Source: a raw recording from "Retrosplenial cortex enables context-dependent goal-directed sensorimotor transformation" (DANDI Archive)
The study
Thirsty head-fixed mice learn to lick for water within 1 s of a 3 ms whisker deflection, but only during one of two background noises, which alternate every 20 trials. Licking after a 10 ms tone is always rewarded. The authors image left dorsal cortex through the cleared skull to study how context changes activity from sensation to movement.

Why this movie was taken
One of many sessions, it is a calcium-insensitive control in awake mouse PB191 (female, P87). The marker is GFP (line inferred), so brightness changes reflect blood, movement or stray light, not calcium. One widefield dF/F panel, single cells unresolved; anterior right, lateral up, midline along the bottom, though it may be rotated or mirrored. The top right corner is outside the brain and can flicker. Grey runs from -3.1% (black) to +6.7% (white), relative to each pixel's 25th percentile in the clip. Pixels 27.8 µm, enlarged 2x; 15 raw frames (100 Hz) averaged per frame, 0.15 s apart, 0-29.85 s; lightly smoothed, no haemodynamic, motion or bleaching correction. Pink noise (whisker rewarded): whisker deflections at 2.9 and 22.8 s, first licks ~3.6 and ~23.3 s, both with water; no-stimulus trial at 11.9 s, no lick response. Other movements are not listed.

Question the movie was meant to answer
What fluorescence changes, if any, appear without a calcium sensor, where, and how do they relate in time to the task events?

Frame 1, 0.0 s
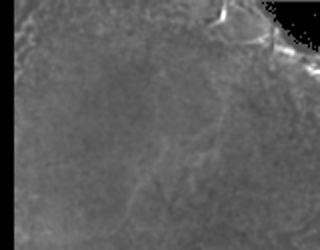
The left dorsal cortex is quiet here, 2.9 s before the first whisker deflection, with GFP fluorescence over most of its surface close to each pixel's low baseline. In a trained mouse, a whisker deflection excites barrel cortex through brainstem and thalamus, and activity can then reach frontal and motor areas that drive licking, with the background noise telling the animal whether licking pays. Here the cells carry GFP, which does not report calcium, so spiking cannot directly brighten it. What can change the signal is blood: haemoglobin absorbs both excitation light and GFP emission, so arterioles that dilate after neural activity or arousal should darken the tissue over about a second or more, while constriction or washout should brighten it. Brain movement can also change it, faster and mostly at sharp edges.

The parenchyma is nearly uniform, slightly brighter toward the posterior medial cortex. Faint branching lines across the central cortex follow what are probably pial vessels, a little brighter than their own baseline; less blood in them or a small displacement would both fit. The strongest signal hugs the anterolateral border in thin bright streaks, where displacement or stray light is likelier than a cortical response. One frame cannot separate these causes.

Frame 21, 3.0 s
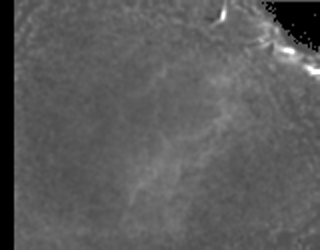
The cortex changes its blood content before any whisker stimulus. Tissue along the branching central vessels brightens over the first 1.5 s, from faint lines to a diffuse band running obliquely from medial cortex toward the anterolateral side, and the band persists. Because the brightening spreads into parenchyma around the vessels, less absorbing haemoglobin there now seems likelier than displacement alone. The rest of the cortex rises slightly until 1.2-1.5 s, then dims, most clearly posteriorly. This slow regional drift resembles the spontaneous vasomotion or arousal-linked tone changes known in awake mice, though an unlisted movement could have set it off. On top of it, the whole surface flickers by a tenth or two of a percent about every 0.45 s, most strongly near the midline trunk; breathing would fit, but a faster heartbeat aliased by the 0.15 s averages could look the same.

The whisker deflection came only about 0.1 s ago, too recently for arterioles to have dilated, and barrel cortex shows no distinct focus. Only in the last 0.15 s do the streaks at the anterolateral border change shape and the ripples at the posterolateral edge fade; such an abrupt, edge-bound change fits a small brain shift, perhaps from whisking or a startle, but the timing cannot prove that the deflection caused it.

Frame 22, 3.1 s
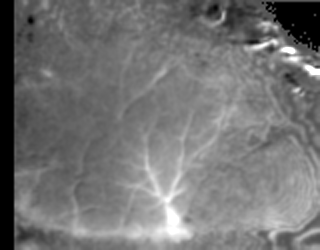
The veins draining dorsal cortex probably lose blood abruptly, as part of a larger mechanical disturbance of the brain. Within one 0.15 s step, about a quarter second after the whisker deflection, branches converging on a midline trunk brighten, as does the midline strip they join, presumably the superior sagittal sinus. These vessels brighten across their width, mostly without a dark flank, so less absorbing haemoglobin inside them fits better than a sideways shift alone. Paired bright and dark fringes anterolaterally and concentric ripples at the anteromedial pole show that tissue also moves, strengthening the earlier suspicion of a brain shift.

A startle or body movement that changes venous pressure or presses cortex toward the skull could squeeze these thin-walled vessels; in other head-fixed mice, intracranial pressure rises just before locomotion, and even small movements such as twitches can raise it (PMC8802326). Arteriolar dilation would be slower and darken tissue. The parenchyma brightens too, by about 2% in medial and anteromedial cortex, less laterally and hardly at all posteriorly, with no barrel focus. This precedes the first recorded lick at 3.6 s, so spout contact is not the trigger, though preparatory mouth or body movement could be.

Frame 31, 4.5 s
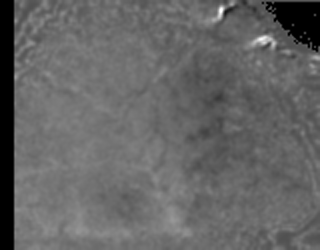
The draining veins and presumed sagittal sinus stay low in blood from the first step until about the first lick, then refill. The midline trunk is near its brightest from 3.1 to 3.6 s, with its base at the display ceiling, dims partly by 3.9-4.2 s, and almost merges with the parenchyma by 4.5 s. The anteromedial ripples and most anterolateral fringes persist through 4.2 s, then largely disappear with the last venous signal. So the brain probably stays displaced while the veins begin to refill, then moves back. Bracing, startle or licking-related movement could do this; the onset before the recorded lick argues against spout contact, but tongue and jaw move earlier. As the trunk dims, lateral and posterior cortex brighten by about 1.5% between 3.8 and 4.4 s, an opposite sign that fits blood being exchanged between tissue and veins, or the brain resettling.

From 4.3 s central to anterior cortex darkens, and by 4.5 s it and a smaller posteromedial patch lie below their surroundings. About 1.5 s after the deflection and 0.8 s after the first lick, this timing fits arterioles dilating and adding absorbing haemoglobin, as neural activity or arousal would drive, though venous refilling may contribute. The patches form no distinct barrel focus, and the fast drop from 4.2 s suggests that the mechanical return unmasked some of the darkening.

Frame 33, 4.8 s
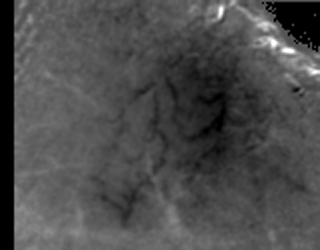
Pial arterioles probably dilate now, adding absorbing haemoglobin along their own course. The diffuse darkening of central to anterior cortex resolves over two successive 0.15 s steps into sharp, branching dark vessels set in a deepening dark patch. The darkest tissue lies between the approximate map positions of the tongue and jaw sensory and motor areas, anterior and medial to whisker cortex. A separate forked vessel appears in the posteromedial patch. Most of these vessels darken across their width without a bright flank, so added blood fits better than a sideways shift.

The presumed draining trunk behaves differently: it brightens again at 4.7 s, then dims partly by 4.8 s, still brighter than its surroundings. This opposite sign weakens my earlier suggestion that venous refilling contributes to the dark patches, and suggests venous emptying was not finished at 4.5 s. Fringes at the anterolateral border also brighten, so the brain is probably still moving.

At about 1.9 s after the deflection and 1.2 s after the first lick, the delay suits neurovascular or arousal-driven dilation. Its spread, with an orofacial centre and no barrel focus, points to licking, reward or arousal as likelier drivers than whisker input alone.

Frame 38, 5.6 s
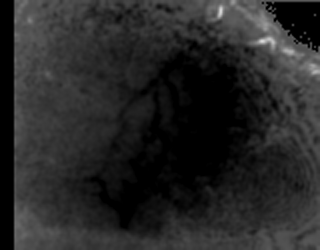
Arteriolar dilation now spreads through a connected pial network and into the tissue it feeds. From 4.8 to 5.1 s the separate dark branches thicken and join, linking the forked posteromedial vessel to those farther lateral. This probably includes anastomoses between anterior and middle cerebral artery territories. The vessels stand out most at 5.0-5.1 s; the parenchyma, already darkening at more than 1% per 0.15 s in the core by 4.8 s, then catches up with them, and the fall spreads to medial cortex until about 5.6 s. The central-to-anterior core passes the -3.1% display floor from about 5.1 s, so its depth and peak are hidden. Posterior and lateral cortex darkens more weakly.

The presumed draining trunk stays bright until 5.1 s, then fades and is lost by 5.6 s. Arterioles standing out first, then parenchyma and veins is the order expected of functional hyperaemia, which strengthens the dilation reading, though darkening tissue may partly mask the trunk. Faint concentric ripples show anteromedially at 5.6 s, so slight movement continues, but movement alone would not darken branching vessels so steadily. About 2 s after the first lick, the breadth still favours licking, reward or arousal over whisker input alone.

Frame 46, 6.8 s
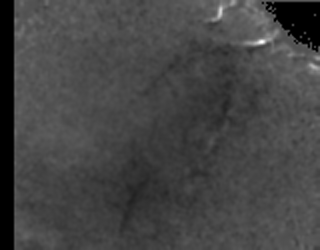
The pial arterioles probably constrict back toward resting tone, and flow clears the extra absorbing haemoglobin from the cortex. The central-to-anterior core starts to rise off the display floor at about 5.7-6.0 s; about half of the visible darkening is gone by 6.3 s and roughly two thirds by 6.8 s. The lateral branches fade first. The posteromedial fork outlasts the tissue around it, still sharp at 6.3 s and thin by 6.8 s, which fits vessels having the largest blood change and so staying visible longest. Posterior cortex returns close to baseline.

Most of the response thus rises and falls within about 3 s of the first lick, as expected of a brief, phasic dilation. One step at 6.0-6.2 s lifts core, lateral and posterior cortex together, rather fast for vessels alone. The anteromedial ripples vanish at 6.0-6.3 s, so settling of the brain may contribute. A bright-dark pair along an anterior vessel persists from 6.2 s, and the anterolateral streaks remain, suggesting that a small displacement has not fully reversed. No bright venous trunk returns.

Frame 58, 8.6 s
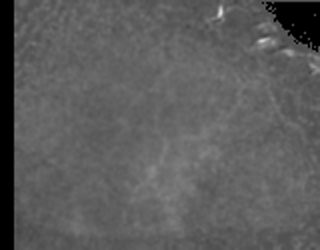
The pial arterioles probably keep constricting while the draining veins fill and then empty abruptly. The leftover dark core and posteromedial fork fade by about 7.4 s. The presumed draining trunk, bright at 3.1-5.1 s, now has the opposite sign: it shows faintly dark near the midline at 7.0 s, sharply as a dark tree at 7.5 s, weakly at 7.7-7.8 s, and as a dark Y joining a dark midline strip at 8.0 s. Veins filling after arterioles fits outflow of the earlier hyperaemia. The trunk comes and goes about every 0.45 s, the spacing of the small rhythm seen before the stimulus, so breathing or heartbeat probably modulates venous volume. It then vanishes within about 0.2 s by 8.2 s, as parenchyma brightens by about 0.6% over nearly the whole surface. That is too fast for washout alone and suggests a change in venous pressure or brain position. Anterolateral bright-dark fringes strengthen at 8.0-8.2 s, and ripples return posterolaterally, supporting movement.

By 8.6 s the central branches and nearby medial tissue are brighter than the low-percentile reference, but no brighter than before the stimulus. The arterioles have probably returned to resting tone; an undershoot below it is not shown.

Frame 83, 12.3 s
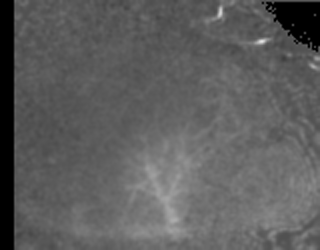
The draining veins and surrounding medial-to-central cortex probably lose blood gradually, over seconds rather than in one abrupt step. The trunk that showed as a dark Y at 8.0 s is faintly bright by 9.2 s. Its tributaries emerge by 10.5 s, and it remains a sharp bright tree joined to the midline strip at 12.3 s. The nearby parenchyma brightens diffusely toward anterolateral cortex, strongest around 10.5-11.1 s, then partly fades while the veins persist; posterior and lateral cortex dims most. A thin bright posteromedial branch beside the trunk, probably part of the arteriolar fork, shows at 10.4-10.8 s but fades by 11.4 s. Constricted arterioles feeding less blood into the veins could thus start the change, but do not readily explain why the veins keep gaining contrast afterwards.

Anteromedial ripples strengthen gradually from about 9-10 s, so pressure or displacement may help keep the veins empty. This slow build-up, starting before the no-stimulus trial at 11.9 s, shows that venous brightening needs no whisker stimulus, weakening any specific link between the 3.1 s event and the deflection before it. The anterolateral streaks also flare at 11.7 s, before that trial, and subside by 12.3 s, probably reflecting unlisted movement.

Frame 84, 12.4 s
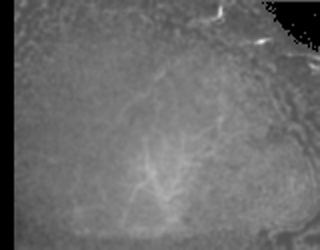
The cortex brightens abruptly, probably through a pressure change or movement that adds to the slow venous emptying. Within 0.15 s the parenchyma brightens by about 1% over most of the dorsal surface, most in central and lateral cortex and least along the midline. A previously indistinct oblique vessel appears farther lateral, and upstream tributaries of the presumed draining tree stay visible. The medial trunk brightens only slightly, less than the tissue around it, so its contrast falls: the veins are not simply emptying further.

Arteriolar constriction is too slow for so broad a step. Compression expelling blood from small vessels, or a small shift in brain height or position, fits better; dark patches beside parts of the oblique vessel favour some displacement. Ripples strengthening slightly at the posterolateral and anteromedial edges also support movement.

This differs from the 3.1 s event, when veins brightened far more than parenchyma and the anterolateral border shifted. It comes about half a second into a no-stimulus trial without a lick response, so neither whisker deflection nor rewarded licking is required for so broad a brightening; an unlisted body or facial movement is a possible trigger.

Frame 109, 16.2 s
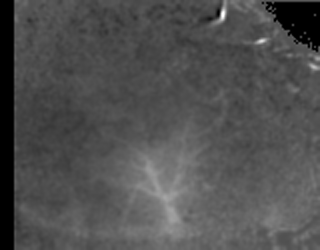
The draining veins stay low in blood while the rest of the cortex brightens and dims repeatedly, ending dim at 16.2 s. The presumed medial trunk remains a bright tree throughout. Posterior and lateral parenchyma dims by 13.1 s, rises at 13.7-13.8 s, dims by 15.0 s, rises at 15.3-15.5 s and dims again by 16.2 s, with the oblique lateral vessel brightening in step. So the 12.4 s brightening now looks like one of several brief surges rather than a single event. Repeated body movement or breathing-linked pressure changes could cause them; the upstrokes, some completed within 0.15 s, are too quick for arteriolar tone alone.

The anteromedial ripples weaken and are nearly gone by 16.2 s, yet the trunk stays bright, so the displacement they mark is probably not what keeps the veins empty. A bright-dark pair at the anterolateral border, present from 14.4 s, suggests a small residual shift there.

No dark arteriolar network appears within 4.3 s of the no-stimulus trial. This one comparison favours licking, reward or associated arousal over these movements as the driver of the earlier dilation.

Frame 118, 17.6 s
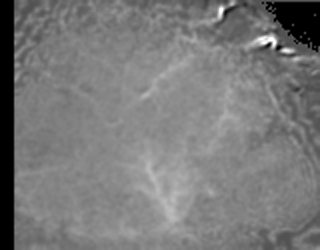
A stronger mechanical disturbance probably squeezes blood from the cortical veins and sagittal sinus, then releases them. The anterolateral streaks flare and the trunk begins to brighten at 16.4 s; by 16.5 s the medial tree and midline strip brighten sharply, and separate posterior branches draining toward the midline appear. Concentric anteromedial ripples return, while the anterolateral border and posterolateral corner darken past the display floor by 16.6-16.8 s, so the brain probably shifts or tilts as its veins empty. This state holds until about 17.1 s, resembling the 3.1-3.6 s event but far from any listed stimulus; an unlisted body movement is likely.

From 17.4 s the veins refill and dim, while the parenchyma brightens over almost the whole dorsal surface, most in lateral and posterior cortex. The same opposite signs appeared at 3.8-4.4 s, suggesting that such events include a later phase in which tissue and veins exchange blood or the brain resettles. Residual ripples and a shifted anterolateral streak show incomplete return. No dark arteriolar network has appeared, but about 1.1 s is early to exclude dilation.

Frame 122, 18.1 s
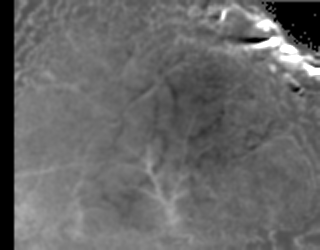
The pial arterioles of central and anterior cortex probably dilate again, in the same places as at 4.5-4.8 s. Until 17.9 s the draining veins empty once more, so their refilling at 17.4 s was brief. Within two 0.15 s steps the tissue then darkens and sharp, dark branches appear beside the oblique lateral vessel and farther anterior, with a weaker posteromedial patch. The darkest tissue again lies near the tongue and jaw areas. The venous trunk dims only partly and stays bright, so arterial and venous compartments again have opposite signs.

The anteromedial ripples weaken as the darkening starts, so brain resettling may sharpen its onset. Saturated anterolateral streaks, present from 17.7 s, mark a shift that has not reversed.

This comes about 1.6 s after the movement-like event near 16.5 s, with no listed stimulus or reward. That weakens my preference for task reward over movement: arousal or vigorous movement may suffice to drive the dilation, and its orofacial centre makes unlisted licking or mouth movement a good candidate.

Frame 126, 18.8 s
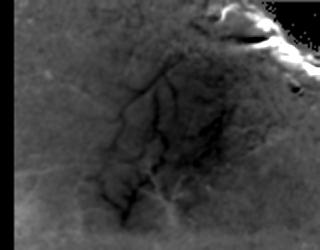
The pial arterioles keep dilating, and the added haemoglobin now spreads through a connected network into the tissue. Between 18.3 and 18.8 s the central branches thicken and darken steadily, and the posteromedial fork goes from a faint trace to one of the darkest structures, much as at 4.8-5.3 s. The oblique lateral vessel, bright at 18.1 s, turns dark along its length by 18.3 s, so it is probably an arteriole, and its earlier brightening need not mean venous emptying.

The draining trunk holds its brightness until about 18.5 s, then dims along with the surrounding tissue while staying brighter than it. Venous filling may be starting, but darkening parenchyma could account for this. Posterior and lateral cortex also dims, more weakly.

The posterolateral ripples fade, yet the anterolateral streaks barely change as the vessels darken, which favours dilation over movement. Recurrence of this network without a listed task event strengthens the case that arousal or unlisted movement can recruit it.

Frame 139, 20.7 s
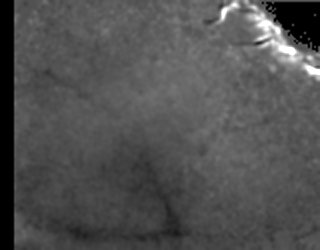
The pial arterioles probably constrict again, and the draining veins then fill as the extra blood leaves the cortex. The dark vessels stand out most at 18.8-19.1 s. By 19.4 s the lateral and anterior branches are fading, while the posteromedial fork stays dark and outlasts them until about 20.4 s, much as at 5.7-6.8 s. The trunk is still clearly bright against the tissue at 19.4 s, so any venous filling at 18.5-18.8 s had not gone far.

At 19.5 s the trunk, midline strip and posteromedial cortex dim in one step, while medial tissue reaches its darkest. In the next two steps, by 19.8 s, the trunk is lost, the anterolateral fringes change and much of the central and lateral tissue recovers. Such quick steps of opposite sign suggest the brain moved and venous pressure changed, on top of slower constriction.

The midline strip darkens against its surroundings from 20.1 s, and by 20.7 s the trunk is dark too. A posterolateral vessel also goes from faintly bright to dark, so it is probably a vein. This repeats the arterial-then-venous sequence of 4.5-8.0 s, with no listed task event and before the 22.8 s deflection.

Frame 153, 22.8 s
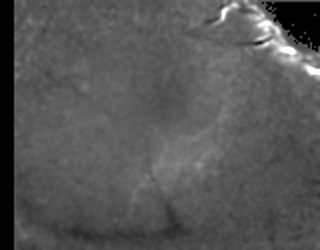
The pial arterioles probably constrict back to resting calibre while the draining veins still carry the earlier extra blood. Lateral to central cortex, the former dark core, brightens first, as a broad patch strongest at about 20.9-21.3 s that partly fades by 21.8 s. The diffuse dark haze around the medial trunk clears by about 21.5 s, leaving a narrow dark Y joined to the dark midline strip, so tissue seems to lose its excess haemoglobin before the large veins do. Central branches brighten from 21.0 s and, with the medial parenchyma around them, peak near 22.0-22.7 s. A thin posteromedial branch beside the trunk, probably part of the fork that was dark at 19-20 s, is bright by 22.8 s.

The anterolateral streaks change little and no ripples appear, so these slow changes need little movement. The bright central band resembles those before 3 s and at 8.6 s and is no brighter, so it probably marks resting tone; a post-dilation undershoot is not shown.

A faint dark patch forms farther lateral by 22.4 s, roughly between the map positions of whisker and tongue or jaw sensory cortex. It precedes the deflection, which arrives only now, so it cannot be a whisker response and must be discounted when judging what follows.

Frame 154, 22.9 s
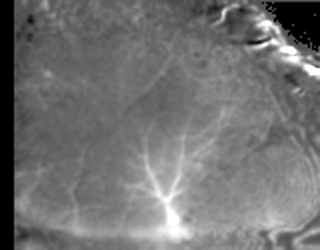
The draining veins and presumed sagittal sinus probably expel blood abruptly, within about 0.3 s of the whisker deflection. In one 0.15 s step the medial trunk flips from a dark Y to a tree so bright that its base saturates, the midline strip brightens with it, and separate posterior branches draining toward the midline appear. The trunk brightens across its width, which favours lost haemoglobin, but ripples at the anteromedial pole and altered anterolateral fringes show that the brain moves too. The oblique lateral vessel, probably an arteriole, also brightens, with darker tissue along one side, so displacement may explain it.

This closely repeats 3.1 s and again precedes the first recorded lick, expected near 23.3 s. Both deflections here show it, but both also lead to licks. In two other GFP mice of this dataset, three deflections without a lick gave no such venous step, whereas one rewarded lick trial in each mouse did. Movement preparing or accompanying the lick, including bracing, is therefore a likelier trigger than the deflection itself, although 16.5 s shows that no listed event is needed. Barrel cortex shows no distinct focus; the weak dark lateral patch was already there.

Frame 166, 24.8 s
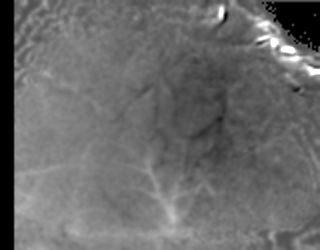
The pial arterioles of central and anterior cortex probably begin to dilate while the draining veins are still partly emptied. The trunk and midline strip brighten further to a peak near the expected first lick at 23.3 s and stay bright through 24.1 s, while the anteromedial ripples and dark anterolateral border persist. Tissue anterior to the trunk looks dark beside it through this period, but its brightness hardly falls until 24.3 s, so at most faint flecks mark an earlier start.

From 24.3 s the core darkens steadily, just as the veins partly refill and the border recovers in a quick step, probably as the brain shifts back. As at 4.3 s, this return may unmask part of the darkening. Posterior cortex brightens meanwhile, peaking near 24.6 s, the opposite sign to the veins, as at 3.8-4.4 and 17.4 s. Dark branches sharpen by 24.8 s, about 2 s after the deflection, close to the 4.8 s delay. The patch lies anteromedial to the pre-stimulus one, nearer the tongue and jaw areas, so it is probably a new response. The trunk remains bright, and no barrel focus appears. Fresh posterolateral ripples and flaring anterolateral streaks show continuing movement; the oblique vessel's bright-dark pairing may be displacement.

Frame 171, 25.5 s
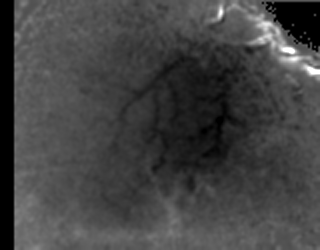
The pial arterioles keep dilating, and the added haemoglobin spreads from the branches into the tissue they feed. From 24.8 to 25.5 s the central and anterior branches thicken and the parenchyma around them darkens steadily. The oblique lateral vessel loses its bright-dark pairing and turns dark along its length, as at 18.3 s, supporting its identity as an arteriole. The posteromedial fork appears only faintly.

The draining trunk brightens again at 24.9 s, then dims. While it is still bright, a darkening arteriole ends beside its upstream tip; opposite signs in such close neighbours argue against movement or a broad illumination change. By 25.5 s the tributaries are nearly lost and only the base remains, with less contrast against the tissue, so venous refilling is probably starting.

The ripples fade during the darkening, so some settling accompanies it. The delay and breadth closely repeat 4.8-5.6 s, making this a reproducible response in rewarded trials, still without a barrel focus, though 18 s shows that neither stimulus nor reward is required.

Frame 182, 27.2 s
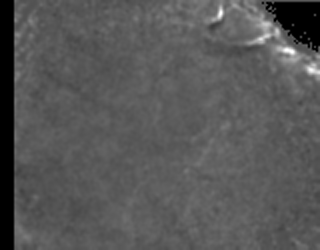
The pial arterioles probably constrict back to resting tone, and the cortex clears the extra haemoglobin more slowly than the vessels narrow. From 25.5 to 26.1 s the oblique lateral arteriole and most central branches fade, the anterior branch lasting longest. A diffuse dark haze, with hardly any vessels left in it, remains over central to medial cortex at 26.4 s and is nearly gone by 26.9 s. This order fits arterioles closing first while capillaries and venules still hold blood; at 6.3 s, by contrast, the posteromedial fork outlasted its surroundings.

The draining trunk and midline strip lose their brightness between 25.8 and 26.1 s, as expected if veins refill. However, no dark Y has formed by 27.2 s, 4.4 s after the deflection, although one was visible 4.1 s after the first, so venous overfilling is a less consistent sequel.

The anterolateral streaks change little during most of the recovery, so large movement is not needed to explain it. Faint bright lines near the former anterior branch at 27.2 s may mark the start of an undershoot.

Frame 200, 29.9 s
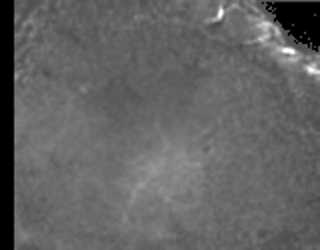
The pial arterioles probably constrict below resting calibre, so less haemoglobin absorbs the GFP signal. The faint bright lines seen at 27.2 s become a connected bright network by 28.5 s. It runs from a thin posteromedial branch, probably part of the fork that darkened earlier, to central branches. The surrounding parenchyma brightens broadly until about 28.5-28.9 s, then the brightness retreats to central-medial cortex while more lateral tissue dims by 29.9 s. A faint dark streak near the midline at 27.6-28.1 s may be weak venous filling, but no full dark Y forms.

The network peaks about 5.7 s after the deflection, the delay at which central branches were bright at 8.6 s. Unlike then, it exceeds the level seen before the first deflection, by about half a percent on average, so this is the clearest candidate for a post-dilation undershoot; spontaneous vasomotion remains possible. Slight anterolateral changes and ripples around 28.5 s show small movement, insufficient to explain this slow rise and fall.

The lateral dimming resembles the patch at 22.5 s. With no stimulus listed here, it probably reflects intrinsic vascular dynamics, and could be mistaken for a sensory response.

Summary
Neurons cannot brighten calcium-insensitive GFP by spiking, so blood and brain position probably set this signal. Three times, the draining veins and presumed sagittal sinus brightened abruptly, as if expelling blood, while edge fringes and ripples showed movement: at 3.1 and 22.9 s, just after whisker deflections, and near 16.5 s with no listed event. Each time, as the veins began to refill, lateral or posterior cortex brightened, and central and anterior pial arterioles then darkened as sharp branches, the tissue falling from about 1.2-1.5 s after venous onset (4.3, 18.0 and 24.3 s). The darkness centred near the tongue and jaw areas and spread through the tissue, as expected when dilating arterioles add absorbing haemoglobin, then mostly cleared within about 2-3 s. Veins turned dark after the first two dilations (7.0-8.0 and 20.1-22.8 s), fitting outflow of the extra blood, but not clearly after the third. The arteriolar territory regained its pre-stimulus brightness near 8.6 and 22.5 s and exceeded it only near 28.5 s, a possible undershoot. Between 9 and 16 s the veins slowly emptied and stayed bright while broad, brief surges crossed the cortex.

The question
The movie answers it partly. Large signals appear without a calcium sensor: midline veins brighten within about 0.3 s of both deflections (3.1, 22.9 s), before first recorded licks, and central-to-anterior orofacial cortex darkens from about 1.5 s, forming sharp branches by 2 s (4.8-5.6, 24.8-25.5 s). Veins show later opposite-signed changes (8.0, 22.8 s). No distinct barrel focus appears. The 16.5-20.7 s sequence shows that no listed task event is required, and the no-stimulus trial also brightens cortex (12.4 s), without arteriolar darkening. Two rewarded whisker trials, one context and unlisted movements leave stimulus, licking, reward and arousal unseparated within this movie. In two other GFP mice of the dataset, three deflections without a lick gave no venous step, while one rewarded lick trial in each, one cued by a tone, did. That favours movement around the lick over the deflection itself, in few trials. Darkening below -3.1% is hidden.

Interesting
1. Venous emptying precedes arteriolar dilation in all three full sequences. One body or mouth movement could raise pressure on the veins first and recruit arterioles later; intracranial pressure is known to rise before locomotion in head-fixed mice (PMC8802326). I am fairly confident of the order, less of the cause, because displacement contributes and its return coincides with the darkening. Jaw and body video, abdominal EMG and two-photon vessel diameters would test it.

2. The medial veins stay bright at 12.3-16.2 s although the ripples nearly vanish and the arteriolar lines had already faded by 11.4 s. Sustained low venous volume, from altered posture or breathing, could explain this better than constricted arterioles. I am moderately confident that it is not just displacement. Haemoglobin-sensitive reflectance near 530 nm, with respiration and head-plate force, would help.

3. A lateral dark patch forms just before the 22.8 s deflection, and lateral cortex dims again at 29.9 s without a listed stimulus. Spontaneous vasomotion could thus mimic or bias a sensory response. I am confident of the timing, but only tentatively of the mechanism. Many stimulus-free epochs with pupil tracking, and whisker mapping of barrel cortex, would show how often this happens.

